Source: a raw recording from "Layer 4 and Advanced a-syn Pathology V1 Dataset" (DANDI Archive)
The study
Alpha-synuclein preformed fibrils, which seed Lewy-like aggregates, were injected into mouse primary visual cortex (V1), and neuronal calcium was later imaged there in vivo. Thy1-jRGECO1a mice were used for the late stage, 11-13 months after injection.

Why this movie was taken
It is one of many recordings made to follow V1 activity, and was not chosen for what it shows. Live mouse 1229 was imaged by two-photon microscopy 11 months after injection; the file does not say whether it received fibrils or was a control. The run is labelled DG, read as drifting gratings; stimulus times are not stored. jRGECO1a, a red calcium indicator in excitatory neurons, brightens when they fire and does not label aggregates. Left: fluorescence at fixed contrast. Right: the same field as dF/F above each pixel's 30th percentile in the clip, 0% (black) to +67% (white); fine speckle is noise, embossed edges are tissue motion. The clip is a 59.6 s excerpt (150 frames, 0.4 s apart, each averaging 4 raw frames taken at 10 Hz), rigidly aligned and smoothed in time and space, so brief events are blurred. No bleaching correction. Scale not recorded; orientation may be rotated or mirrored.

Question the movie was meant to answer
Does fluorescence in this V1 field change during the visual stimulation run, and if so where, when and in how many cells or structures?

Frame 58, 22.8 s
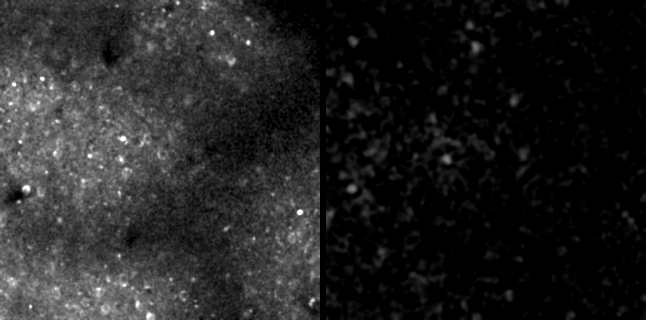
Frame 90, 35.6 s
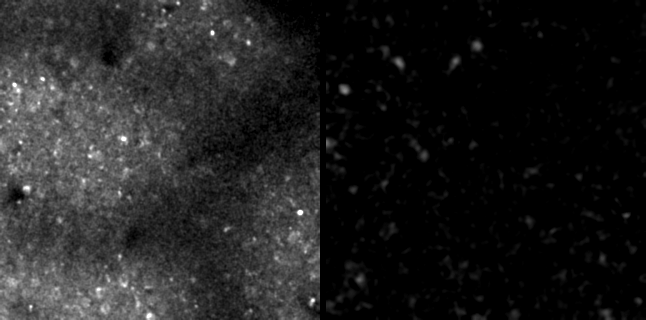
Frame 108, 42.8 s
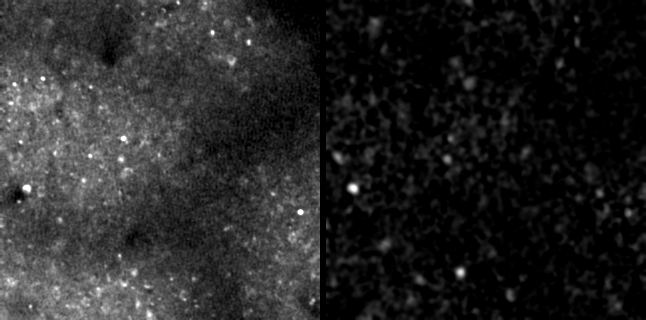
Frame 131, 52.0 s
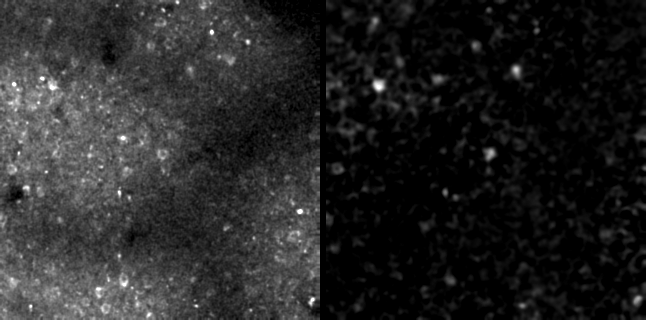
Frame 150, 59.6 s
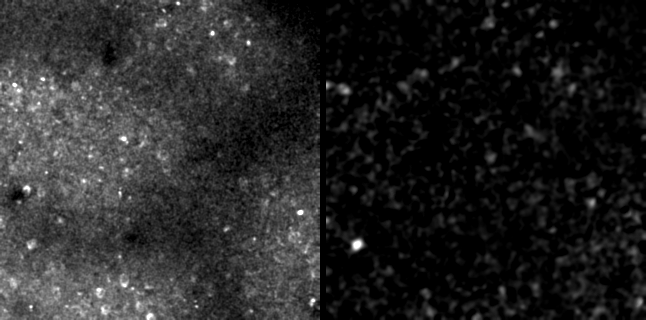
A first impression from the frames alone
A neuron that fires midway between the shared rises. The same soma-sized site is raised at 23.6 s, 47.6-49.2 s (the intense burst at 48.0-48.8 s) and 52.0-52.4 s. The field crests are near 21.6/25.6, 45.6/50.0 and 50.0/54 s, so each event falls close to the midpoint of a cycle, when the neuropil is quiet. The notes treated 48 s as a single burst with a possible return and did not link it to 23.6 s. If the beat is a trial clock, this could be a neuron responding at stimulus offset or between trials, or one suppressed by contrast; that is inference. Three events can share a phase by chance. The later two follow the slight shift from about 43 s, but the 23.6 s event comes from an earlier, steadier view.

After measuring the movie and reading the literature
One neuron's bursts between shared four-second rises
In a live mouse's visual cortex one neuron really did fire three times in the quiet gaps of a shared 4-second brightening, but three bursts from one of 32 repeatedly active sites are too few to show a response to stimulus end, and the same cell was silent in the mouse's other 11-month run.

Tests first, because they decide this. The claim needs stimulus times, and none are stored. It needs replication, and the same cell was silent in the one other movie that contains it. It needs a phase test that survives selection, and none does.

What is seen is real. At the edge of the cell-rich area a soma-sized ring, faint at rest, lights up around its whole rim and fades. Its strongest burst nearly doubles its fluorescence at 48.4 s; events at 23.6 and 52.0-52.4 s are about a third above baseline. The image is steady then, and the peaks stay without neuropil subtraction. A fourth event near 56.6 s overlaps poorly matched frames and is insecure.

The reader's timing also holds. Between the actual neighbouring crests of the field the three events fall at 0.50, 0.64 and 0.42 of the gap. On a fitted 4.0 s clock they look later, 0.51-0.71. Blurring from averaging and smoothing shifted a simulated peak by only 0.05 s.

The 4 s field beat is real, and is the strongest rhythm in four of five other movies, other mice included. That points to a stimulus schedule, but this is inference.

Whether this cell is tied to the beat cannot be told. Three events give a Rayleigh p of 0.12, and circular shifts give 0.4-0.5. One null, which rolls each cycle separately, gives 0.009, but there were 32 repeatedly active sites to choose from. Of those, 19 are at least as phase-tight as this cell. My first count suggested an excess of late cells; with each cell's own intervals kept it vanishes (9 against 11.3 expected), and none of four movies shows one. Cells confined to the first half of the cycle after the crest are instead in excess in two of the four.

In the companion run this patch of tissue aligns at 0.94 correlation. The cell's main-movie events, added to its trace there, would always have been detected, yet nothing above 2.15 SD occurred. Most shared sites were silent there too (42 of 60), so this is a failure to replicate, not a refutation.

An offset or late response remains possible, and late V1 activity after gratings is known (PMC4537103). Sparse firing that happened to miss the crests explains the data as well. Contrast suppression is unlikely, since the cell is dark in most gaps. Nothing bears on synuclein, as the group is unrecorded. The full run folded on stimulus times would settle it.

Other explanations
1. Stimulus-offset or delayed response (about 20%). For: half-rises at raw frame modulo 40 = 21.5, 29.8, 28.8 (33.2 for the insecure event) follow a shared crest near 8. Against: stimulus duration is unknown, half-rises of the clear events spread over 0.8 s, only 3 of 15 cycles respond, and it is silent in the companion run. Decisive test, not possible here: fold the full run on stored stimulus times and directions.
2. Tuned grating response late in the stimulus (about 12%). Cannot be excluded without direction labels; 11 of 19 phase-tight sites peak at 10-20 raw frames, 5 of 19 at 20-40.
3. Contrast-suppressed neuron (about 2%). Against: dark in 12 of 15 quiet gaps or more.
4. Motion, focus or neuropil subtraction (about 1% for the three clear events; more for 56.4-56.8 s).
5. For the beat itself, light leak: in the main movie, 429 and 702 it grows with tissue brightness, which favours indicator signal; in 443, and partly 663, it does not, so a leak or out-of-focus share is not excluded there.

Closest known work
Nearest, PMC4537103 (opened in passages): Funayama 2015; a grating flash in mouse V1 gives an early response and a late reactivation lasting about 2 s, confirmed by two-photon calcium imaging. Same: single-cell activity well after the shared response. Differs: known stimulus times, many trials, and late activity in the population activated early. What is left as new here: nothing established.
PMC5519560 (passages): V1 neuropil follows gratings more reliably than single cells; same contrast of reliable neuropil and variable cells, no late cell claimed in the passages read.
PMC6181368 (passages): Thy1-jRGECO1a V1 grating responses, half-decay about 0.11-0.18 s; too short to carry a crest response across the gap.
PMC6971207 (passages): layer 4 grating responses; no late cell in the passages read.
PMC8643497 (passages): fibril model, cortical calcium in vivo; whisking, not visual stimuli.

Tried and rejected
A group of late cells: withdrawn. A check gave 9 of 32 against a uniform null of 4.6, but with each cell's intervals kept the null is 11.3 (p 0.86). Five late windows in main, 429, 702 and 649 gave no excess; an early window (0-0.5) did, in main (13 against 7.9, p 0.017) and 429 (12 against 6.4, p 0.003).
Neuropil over-subtraction: rejected, peaks stay uncorrected. Motion or depth: rejected for the three clear events.
Wrong cell or plane in the companion run: rejected, correlation 0.96 overall and 0.94 around the cell. Missed detection there: rejected by event injection, 4 of 4 event shapes always above 3 SD, median 6.2-22.3 SD; injection does not model motion. Silence is common, 42 of 60 shared sites, so it is weak evidence against.
Stable phase across runs: of 5 sites with at least 2 events in both, 3 kept their phase within 0.14 cycle and 2 moved by about a third.
Onset from file start: crest at raw frame modulo 40 = 8.1, 8.4, 9.3, 12.0, 16.9, 34.9; not aligned over six (p 0.11).
Processing: averaging and symmetric smoothing moved a simulated peak by 0.05 s, far less than the gap. The excerpt is 59.6 of 150 s, so events elsewhere are unseen, and that could change the phase picture.

